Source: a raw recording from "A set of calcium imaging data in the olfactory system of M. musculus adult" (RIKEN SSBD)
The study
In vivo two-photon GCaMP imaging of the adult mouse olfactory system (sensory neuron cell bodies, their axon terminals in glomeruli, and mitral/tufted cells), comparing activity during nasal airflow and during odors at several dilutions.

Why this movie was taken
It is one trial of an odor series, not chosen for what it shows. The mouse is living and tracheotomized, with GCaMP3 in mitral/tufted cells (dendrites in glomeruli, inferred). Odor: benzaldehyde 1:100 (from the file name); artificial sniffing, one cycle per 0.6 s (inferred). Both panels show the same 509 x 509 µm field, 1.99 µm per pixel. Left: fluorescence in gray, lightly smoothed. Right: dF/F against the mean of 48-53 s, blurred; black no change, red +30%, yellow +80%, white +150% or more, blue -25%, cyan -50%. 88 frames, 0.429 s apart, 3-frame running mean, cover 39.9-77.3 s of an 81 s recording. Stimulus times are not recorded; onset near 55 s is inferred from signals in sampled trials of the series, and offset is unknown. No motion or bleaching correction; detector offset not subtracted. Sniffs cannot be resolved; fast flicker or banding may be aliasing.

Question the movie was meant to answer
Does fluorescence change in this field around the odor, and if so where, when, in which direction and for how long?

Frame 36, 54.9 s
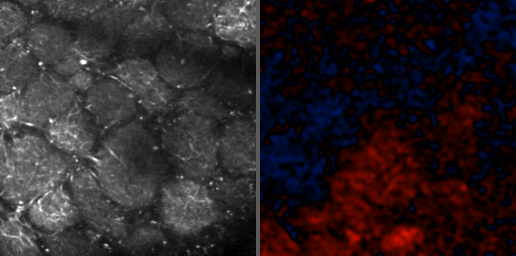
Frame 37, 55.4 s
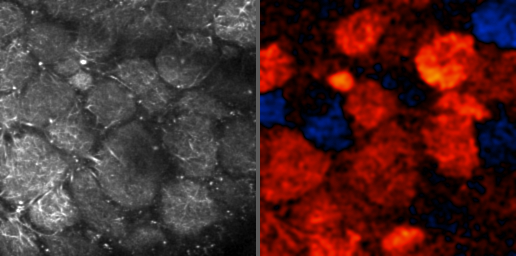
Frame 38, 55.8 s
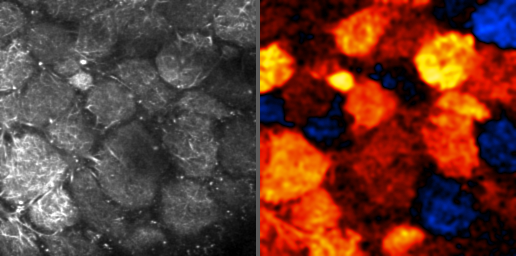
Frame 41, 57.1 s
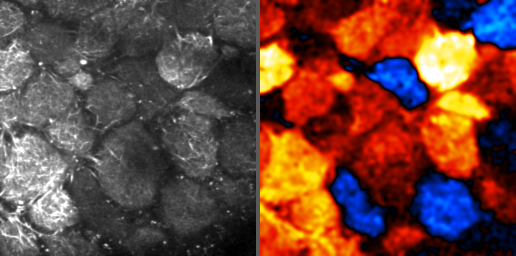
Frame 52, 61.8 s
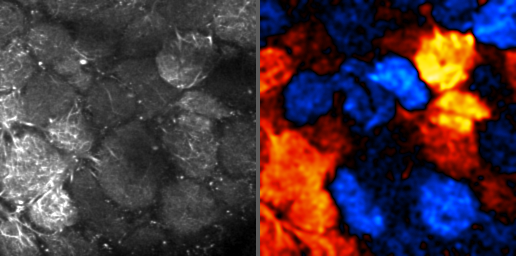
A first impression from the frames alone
The early, fast-fading responders are the glomeruli that become excited again seconds after likely odor offset. Seen: these three rise strongly or early at 54.9-56.2 s and lose their rise within seconds. The small upper-left one goes from about 125% to below reference in about 3 s. They then turn positive at different times, from about 70-73 s (left edge), about 73 s (lower margin) and about 75 s (upper left). Sustained responders behave differently: the lower-left pair and the upper right-central tufts undershoot after offset. Inference: the three may receive the most benzaldehyde-sensitive receptor neurons. At 1:100 those neurons could adapt or enter depolarization block, then resume firing as residual odor falls back into their working range. A single rebound process, or each glomerulus recovering airflow drive at its own rate, would fit too. The notes say repeat trials show the left-edge and lower-margin returns.

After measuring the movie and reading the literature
Some quickly fading glomeruli switch back on later
In three repeats of a strong benzaldehyde stimulus, four of nine mouse olfactory bulb regions that flared and faded quickly were active again seconds after the odor probably ended, while the other five, which faded just as fast, were not.

What cannot be tested here comes first: no dilution, blank-air or receptor-terminal movie was available, so sensitivity and mechanism are inference. The rule in the title also fails its own count: four of nine fast-fading regions return, five do not.

At about 55 s many glomeruli light up together. Some stay lit until about 67 s, when a sharp fall suggests the odor stopped; others go dark within seconds. The three named by the reader do come back. In the main movie left edge, upper-left and lower margin peak at +1.03, +1.23 and +0.54, decline to +0.03, -0.16 and -0.13, and reach +0.45, +0.16 and +0.28 by 77 s. Over three trials they end above reference in 8 of 9 cases, and the late-rise map correlates at 0.91-0.95. Drift, spill and display do not explain it; the choice of reference window could account for upper-left's small positive level but not its rise.

Corrections: left edge fades slowly and never goes below reference, only lower margin is early, and by one frame. A fourth returner, upper-middle, was missed and comes first. A suppressed glomerulus recovers in the same seconds, so late recovery is not confined to early responders.

The 0.6 s sniff aliases to about 0.66 Hz in these frames, and a peak is there. In three of four returners the returned activity carries this ripple, at a phase repeating in all three trials and strongest in the glomerulus core. Lower margin and left edge had almost none before odor. The 3-frame averaging weakens such a ripple but cannot make it. This suggests that each sniff again delivers effective input, and speaks against tonic rebound in these three. It does not separate renewed receptor input from release of inhibition. Against a tidy story, upper-middle returns with no ripple, and a changed sniff phase is also found in three glomeruli that do not return above reference.

The reader's mechanism is already close to published: PMC11633753 shows the most sensitive glomerulus adapting rapidly at strong dose, falling below baseline and rebounding after a dose-dependent delay, with the adaptation present in receptor terminals and modeled as depolarization block. I give that account, limited to the three named glomeruli, about 50%, release from inhibition 25%, airflow recovery 15%, tonic rebound 8%.

The record carries no paper; the likely source, Iwata 2017, could not be read and its Figure S4 may plot these traces. The result is a repeatable case of a known kind, in one field. What may be new is the sniff-locked return in three glomeruli.

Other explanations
1. Bulbar circuit release: lateral or feedforward inhibition relaxes after offset (about 25%). For: a suppressed glomerulus (lower right) climbs from -0.23 toward 0 at 74-77 s and regains ripple at a shifted phase, so late recovery is not confined to early responders; upper-middle returns without ripple; PMC13066794 reports inverted OFF activity and argues sensory inhibition alone is insufficient. Against: the returners were excited at onset, not inverted. Sniff locking does not exclude it. Test needed: receptor-terminal imaging; not available.
2. Recovery of each glomerulus's own airflow drive (about 15%). For: upper-left had a pre-odor ripple and its level was falling during baseline, so its small positive value may be mostly recovery. Against: lower margin and left edge had almost none and overshoot to +0.2 to +0.45. Test needed: blank-air trials; not available.
3. Intrinsic tonic rebound of mitral/tufted cells (about 8%, most plausible for upper-middle). Against in the other three: ripple.
4. Artefact of projection, averaging or excerpting (about 2%). The movie is a single plane with no projection. The 3-frame mean cuts the sniff ripple to 0.19 of its size without inverting it, so it hides rather than creates it, but it blurs onset order by about a frame. The 48-53 s reference can move the zero line, which matters for upper-left (trough to end +0.30, end only +0.15 on average), not for the rise. The excerpt stops at 77.3 s, cutting off the return. Drift, spill and display checked and rejected.

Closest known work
NEAREST: PMC11633753 (opened), Conway et al. 2024. Same: mouse glomerular mitral/tufted imaging; the most sensitive glomerulus goes from sustained to rapidly adapting, falls below baseline at strong dose, then rebounds after the stimulus with a delay growing with strength; the adaptation is also seen in receptor terminals, resists GABA-B/D2 block, and is modeled as depolarization block. Different: ethyl tiglate and hexyl acetate, sensitivity measured, no benzaldehyde or artificial sniffing in the passages read, and no sniff-locked rebound in them. Left as new: only the sniff ripple in the return of three glomeruli, and the benzaldehyde case.

PMC13066794 (opened in part): post-odor OFF activity in mouse glomeruli, anticorrelated with ON; our returners are ON responders that come back.

PMC8059884 (opened in part): inhalation-linked glutamate responses become highly adapting at higher dose; no return in the passages read.

PMC3578271 (opened in part): OFF and rebound responses in juxtaglomerular cells, not principal cells.

PMC11908152 (opened in part): benzaldehyde dose-response shapes of mitral/tufted glomeruli; no rebound found by keyword.

PMC4585128 (opened in part): reduced responses for minutes after 30 s odor, attributed to the periphery; slower.

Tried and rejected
Rejected: "all fast faders return" (4 of 9); peak size predicting return (rho -0.05); "every return is sniff-locked" (3 of 4); "changed sniff phase marks returners" (also in three non-returners); motion or spill as cause of the returns. The lower-right glomerulus keeps its late ripple in the half far from lower margin, so that too is not spill.

Ripple phase holds for polynomial detrending of degree 2-4 and two windows. The same fit finds strong ripple in suppressed and bright glomeruli before odor, and none in a dark patch before or during odor; that patch has weak ripple late (0.005). Left-edge and lower-margin pre-odor ripple is too small for a meaningful pre-odor phase. Frequency resolution over 7 s is poor (broad peak 0.58-0.70 Hz), and aliased phase cannot be turned into milliseconds. The ripple in the 67.8-72.5 s window was weak and inconsistent for left edge.

Not run, because no such movie was offered: blank air, dilutions, receptor terminals. Last search refused.

